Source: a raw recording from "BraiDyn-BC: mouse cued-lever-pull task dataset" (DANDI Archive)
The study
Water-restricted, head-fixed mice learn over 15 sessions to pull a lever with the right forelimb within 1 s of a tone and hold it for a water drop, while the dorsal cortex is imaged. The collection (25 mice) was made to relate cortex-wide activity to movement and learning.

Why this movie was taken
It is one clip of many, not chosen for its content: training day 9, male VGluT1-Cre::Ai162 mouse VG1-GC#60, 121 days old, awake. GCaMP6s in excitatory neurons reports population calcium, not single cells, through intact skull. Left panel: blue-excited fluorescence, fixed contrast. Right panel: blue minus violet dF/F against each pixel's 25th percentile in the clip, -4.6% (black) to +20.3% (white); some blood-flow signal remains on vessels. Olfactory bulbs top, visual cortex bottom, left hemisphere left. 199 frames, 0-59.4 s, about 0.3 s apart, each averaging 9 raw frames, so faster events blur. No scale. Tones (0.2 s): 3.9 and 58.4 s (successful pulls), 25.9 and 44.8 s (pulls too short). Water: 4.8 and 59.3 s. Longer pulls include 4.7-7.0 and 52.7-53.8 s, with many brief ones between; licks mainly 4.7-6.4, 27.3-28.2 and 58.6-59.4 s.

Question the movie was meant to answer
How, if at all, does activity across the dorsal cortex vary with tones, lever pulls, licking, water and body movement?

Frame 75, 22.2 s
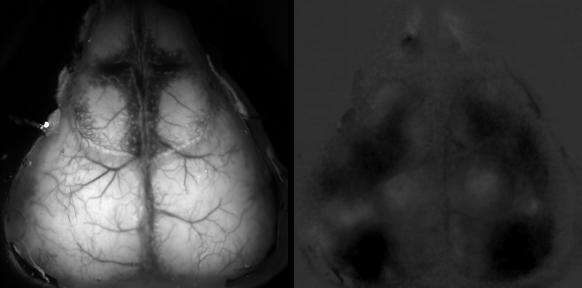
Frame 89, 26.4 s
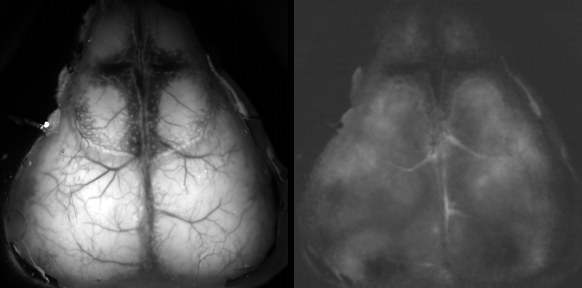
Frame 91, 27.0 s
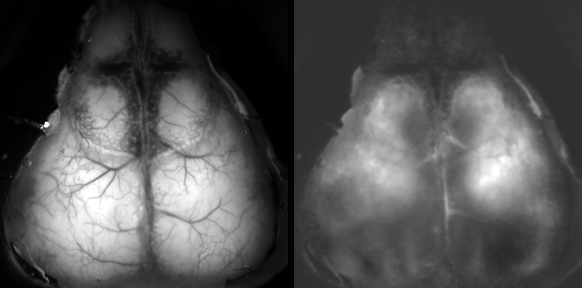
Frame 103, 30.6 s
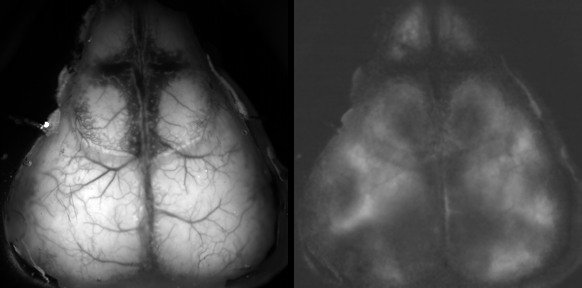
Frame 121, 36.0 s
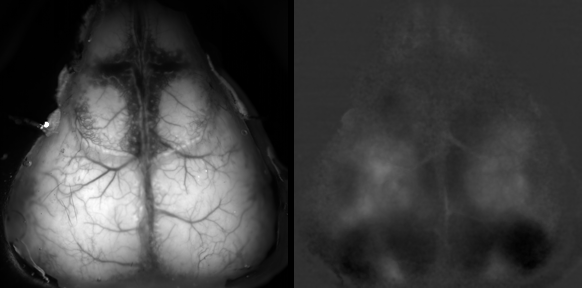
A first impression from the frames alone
Medial frontal patches, dim during movement, become locally active in quiet states. In strong movement responses (27.0, 28.8, 46.2 s) two rounded medial frontal patches are dim islands beside bright lateral frontal cortex. At about the same positions they stand out faintly at 20.1-21.9 s. At 44.1 s they brighten clearly, with a compact focus on the right, while limb cortex is below baseline and less than 1 s before a tone. The notes describe these patches mainly as weakly recruited; the frames suggest a partly opposite pattern. Inference: they may belong to a secondary motor or cingulate network engaged in waiting, orienting or internally driven states.

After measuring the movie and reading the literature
Medial frontal patches are most active during movement
Two spots near the middle of a mouse's frontal cortex briefly glow once while nearby movement areas are quieter, but across all six recordings they are brighter when the animal moves than when it is still, so they do not look like a separate resting network.

The tests that would decide a waiting network (atlas registration, 30 Hz traces, pupil and face video, full sessions) could not be run here. Several tests that could be run went against the first reader, and some against my own first reading.

The first reader saw two medial frontal patches, dim in movement and bright in quiet moments. In this movie's strong responses they are dim only by comparison: they rise to 4.5-6.4% while lateral frontal cortex reaches 11-15%. In 6 of 6 movies, from four mice, medial signal is higher in movement than in quiet. The quiet-versus-movement opposition is therefore not supported. The dim islands themselves were found only in this mouse.

The three named moments are not one event. At 20.1 s the medial signal is barely above zero. At 21.6 s the pattern is opposite to 44.1 s, just after a lever pull and with limb cortex recently active. Only 43.5-44.4 s is a clear local event: a right focus at about 4-5%, noise 0.3%, present in blue light alone, with no image shift. The dark limb cortex around it is partly a product of the blood-flow subtraction, since right limb cortex is slightly positive in blue alone at 44.1 s.

Is that event preparation for movement? It runs on into the tone at 44.8 s and the pull at 45.4 s. Around un-cued pulls, medial cortex reaches half-rise before limb cortex in 17 of 26 scorable pulls and after it in 4 (three mice). But its lead over lateral frontal cortex is not significant (13 earlier, 7 later of 22), it does not lead retrosplenial cortex, and its residual is raised in the last frame before the pull in only 18 of 32 pulls. The return of the 44.1 s pattern before pulls (8 of 12) vanishes when limb cortex is masked (4 of 10, 3.7 expected). A visual and retrosplenial surge at 43.2-43.5 s is an equally visible antecedent. So preparation is about as likely as not for this event; the cause is untested.

Processing limits: averaging nine raw frames blurs order below 0.3 s; the 25th-percentile baseline of each clip sets what counts as above or below zero; the frontal bone window may shape the ovals; one minute per session is a small excerpt; load is a 2 s mean.

Nearest opened paper: PMC8186564 reports MOs, cingulate and retrosplenial activity earliest before licks and anticipatory MOs activity. The source text describes MOs around pulls but, in the passages read, no quiet-state patches. What remains is one local event and a low-gain region in one mouse.

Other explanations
1. Visual/retrosplenial-to-frontal sweep or rebound from a low state as cause of 44.1 s: visual cortex reaches 10.4% at 43.2 s, retrosplenial 3.2/4.6% at 43.5 s, medial jumps at 43.5 s from -2.6 to -3.3%; the visual surge is also in the blue map. One event; compatible with preparation. About 25%.
2. Distinct waiting or internally driven network (first reader). For: medial exceeds lateral in 46% of quiet and 9% of moving frames in this movie; residual mildly raised 0.6-1.2 s before 21 missed tones in other mice (z about 2.0-2.2, uncorrected); 44.1 s pattern has no pull link once limb is masked. Against: raw medial signal is near baseline in quiet and higher in movement in 6 of 6; main-movie residual has no relation to load (0.05); the quiet excess is what a low-gain signal could give near baseline (inference). About 10%.
3. Lower gain alone, no timing difference: lateral explains 54-62% and lateral + global 75-79% of medial variance; no significant lead over lateral. Cannot be excluded away from 44.1 s.
4. Unseen small movement of face, paw or body at 43.5 s: load is only a 2 s mean and no video was available. About 15%, overlapping with the main explanation.
5. Artefact of the event itself: under 5% (blue alone, no shift), but the dark limb surround is partly made by subtraction.

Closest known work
Nearest: PMC8186564 (opened, passages): wide-field imaging; lick-related activity earliest in MOs, anterior visual, ACAd and RSPd, 320-360 ms before the lick; anticipatory MOp/MOs rise before trial onset; visual then motor recruitment without overt movement. Same: early medial frontal and retrosplenial recruitment. Differs: visual task, licking. PMC9671502 (opened, passages): self-initiated lever pulls preceded by motor-cortex inhibition from about 5 s; resembles the limb trough; medial patches not described in passages read. PMC10120783 (opened, passages): larger M2 role in self-driven locomotion transitions, mainly connectivity. PMC7617973 (opened, passages): separates aM2 and pM2; label only. PMC12307678 (opened, passages): source. Left as new: only the description of one compact right focus at 44.1 s and low-gain islands in one mouse.

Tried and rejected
My own earlier claim that medial patches lead pulls generally was tested per pull and narrowed: a lead over limb cortex only. The 8 of 12 recurrence result was withdrawn as evidence after the frontal-only mask and higher thresholds failed. First island detection picked cortex edges and its zero overlap scores mean nothing; the second failed on the left, so fixed circles were used. Pre-tone residual rise in this mouse (z 2.5-2.8, 12 tones) includes the event under test. Right-left asymmetry is not a stable feature: foci correlate 0.94-0.98 in all movies. Missed tones: medial z at most 1.0, lateral 2.9. Most tests are uncorrected for multiple comparison.

